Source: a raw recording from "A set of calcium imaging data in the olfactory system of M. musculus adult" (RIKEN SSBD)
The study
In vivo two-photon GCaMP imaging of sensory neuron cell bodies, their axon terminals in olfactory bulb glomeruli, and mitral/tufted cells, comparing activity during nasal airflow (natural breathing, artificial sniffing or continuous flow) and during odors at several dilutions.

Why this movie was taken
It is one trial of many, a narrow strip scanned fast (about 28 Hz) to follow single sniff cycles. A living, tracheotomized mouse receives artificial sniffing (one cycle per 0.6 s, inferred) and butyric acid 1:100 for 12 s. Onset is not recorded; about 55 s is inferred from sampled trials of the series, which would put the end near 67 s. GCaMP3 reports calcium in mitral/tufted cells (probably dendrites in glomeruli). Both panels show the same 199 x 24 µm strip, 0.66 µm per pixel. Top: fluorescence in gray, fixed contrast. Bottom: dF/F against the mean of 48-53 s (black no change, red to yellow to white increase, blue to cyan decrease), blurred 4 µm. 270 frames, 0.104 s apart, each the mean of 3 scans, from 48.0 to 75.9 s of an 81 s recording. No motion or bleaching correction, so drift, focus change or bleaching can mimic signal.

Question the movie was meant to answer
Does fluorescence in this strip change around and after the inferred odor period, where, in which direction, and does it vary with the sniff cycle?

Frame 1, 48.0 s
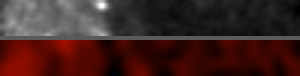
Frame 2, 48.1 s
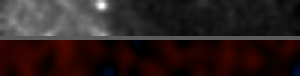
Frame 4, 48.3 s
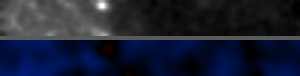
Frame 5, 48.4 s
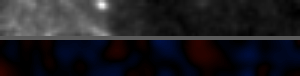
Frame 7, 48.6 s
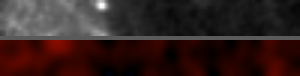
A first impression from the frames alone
The post-odor deficit may expose the zero-input calcium floor hidden inside the pre-odor baseline. This uses the measured values in the notes: pre-odor swing about 18% with a fall of about 0.3 s, and a post-odor decay constant near 0.33 s. A passive fall of 0.3 s covers about 60% of the distance to its asymptote, so an 18% fall from +9% points to a floor near -21%, close to the observed silent level of -22 to -25%. In the recovered rhythm (peaks -14%, troughs -22%) the floor comes out near -27%: peaks rise while troughs stay near the silent level, instead of the whole trace shifting up. Inference: F0 contains roughly a fifth of sniff-driven signal, and no suppression beyond removal of that drive is needed. For odor cycles the same sum gives a floor near +2% early and -12% late, so a genuine between-sniff input shrinks during odor.

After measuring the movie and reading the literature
Post-odor silence reveals hidden activity in resting baseline
In 4 of 4 trials of one odor in one mouse olfactory glomerulus, the glow fell about a fifth below its resting level when the odor ended, although nearby tissue kept following the artificial sniffs; so the resting glow contained activity that could be removed, but whether the new level is a true zero-input floor is untested.

The test that would decide this finding, stopping the pump in clean air, is not among the available movies. What follows concerns one glomerulus and one odor in four trials.

Seen in 4 of 4 trials: before odor the glomerulus brightens and dims with each 0.60 s artificial sniff, by about 17-19% of resting fluorescence. At odor end it relaxes within about a second to a flat level 18-25% below its pre-odor mean and nearly stops following the sniffs, while the rest of the strip goes on oscillating, so the pump was running. When rhythm returns, peaks rise first and troughs remain within two points of the silent level. Drift reaches about 1.4 um in one trial, but the deficit is the same in three trials that barely moved.

The first reader proposed that this level is the zero-input floor and that each sniff's falling phase already points to it. Before odor the sum works: with a decay of 0.33 s it lands within 3.3 points of silence in 4 of 4 trials. Two results weaken that agreement. In the main trial the answer slides from -21 to -13.5% when the decay is taken as 0.18 s. And the same sum, applied to the final odor fall whose end is observed, is too high in 4 of 4, by 5 to 20 points. Simulated frame averaging and rounded peaks explain only part of that error; the rest is unexplained.

For the odor period, the reader inferred input between sniffs that shrinks with time. Matched by pump phase, the final fall follows an ordinary late-odor cycle to its trough in 4 of 4 trials and only then continues down to silence. The calculated floor of -12% is thus no evidence of between-sniff input, although odor lingering in both falls could hide some. Against my reading, early-odor falls keep a slightly larger share of their height than late ones in 4 of 4 (0.52-0.56 versus 0.48-0.51). Shrinking input or level-dependent indicator decay could cause this.

Recovery cycles fall proportionally further than pre-odor cycles, hinting that a tonic input is also missing, but the gap nearly closes in one trial after removing neighbour light, and there are only two to four peaks each.

The safe conclusion is that odor exposure can remove activity worth at least about a fifth of F0 in this glomerulus. Lost drive is the simplest cause; it is untested. The nearest paper opened, PMC13116878, already shows removable, partly airflow-driven resting calcium. What remains is its rapid loss after odor during continued sniffing, which the source paper, not accessible, may contain.

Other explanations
1. A tonic between-sniff component is lost as well (about 30%, can coexist). For: recovery cycles keep a smaller fraction at 0.31 s than pre-odor cycles in 4 of 4 (raw means 0.18 versus 0.44). Against: after removing sniff-locked contamination the gap nearly closes in trial 29 (0.41 versus 0.44); 2-4 recovery peaks per trial; the pre-odor extrapolation needs no tonic part at tau 0.33 s; broader input would look the same.

2. Active inhibition below the zero-input level (about 15%). For: not excluded without a pump stop; recovery extrapolates 2-3.5 points below silence in 4 of 4 raw, so silence need not be biased upward. Against: plateau flat; after contamination is removed the recovery extrapolation lies within 2 points of silence, with mixed sign.

3. Between-sniff input that shrinks during odor (about 30%). For: retained fraction falls in 4 of 4. Against: late-odor falls match the fall into silence in 4 of 4; lingering odor after offset could hide such input in both, so it is not excluded, only not shown.

4. Indicator non-linearity or level-dependent decay (about 35% contribution). For: smaller transients fall proportionally faster (early odor > late odor > pre-odor > recovery). Against: local tau in the final fall is roughly constant over most of its range.

5. Focus shift, drift or bleaching as the main cause (under 5%). For: drift of about 1.4 um in trial 26 and a changed glomerular pattern (0.64-0.83). Against: the deficit is present in three trials with shifts of 0.2 pixel or less, is confined to one glomerulus and appears within about 1 s.

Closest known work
Nearest: PMC13116878 (passages read). Same: resting glomerular calcium in awake mice contains removable activity, lowered by TTX, OSN ablation or nostril plugging and partly airflow-driven. Differs: ratiometric sensor, minutes to hours, no sniff-by-sniff or post-odor floor. Left as new: the loss within about 1 s of odor end while sniffing continues, in one glomerulus (4 of 4 trials).

PMC8059884 (passages read). Same: suppressed mitral/tufted calcium nearly always comes with reduced glutamate input. Differs: passages read concern odor responses, not the period after odor.

PMC7378796 (passages read). Same: baseline sniff-locking of OSN terminals and mitral/tufted calcium. Differs: no post-odor deficit in passages read.

PMC4585128 (passages read). Same: weaker glomerular responses after 30 s of odor, attributed to the periphery. Differs: later odor pulses on a minutes scale, not resting level.

PMC5719977, PMC3610170 (passages read): background adaptation and sniff-dependent signals; no matching result in the passages read.

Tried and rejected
- Level plus tau x slope: depends on tau and on correction for frame averaging; minimum biased low by noise. With the offset tau near 0.3 s it gives floors below silence, which neither supports nor excludes the reader's claim. Trial 29's final peak was chosen wrongly there and corrected in a check.
- Final fall as a template for the floor: sensitive to frame timing; replaced by the phase-matched test.
- Simulated cycles: tau 0.16-0.33 s with 0-50% tonic input all resemble pre-odor cycles, so waveform does not give the tonic share.
- My first account of the estimator's bias as rounded peaks: simulation explains only part. The rest may be input or odor persisting past the peak; untested.
- Fast recovery as proof of a short decay: weakened once contamination was removed. The contamination-corrected pre-odor value for trial 28 (0.62) includes the irregular cycle and was not re-picked.

Could processing make the result? Three-scan averaging and 0.104 s sampling distort peak-to-trough sums but cannot make a sustained deficit. F0 from 48-53 s sets the zero; the uncorrected detector offset makes deficits too small in percent. The 4 um blur and out-of-focus light mix some of the neighbour's rhythm into the glomerulus. The excerpt ends at 75.9 s, so full recovery is not seen.

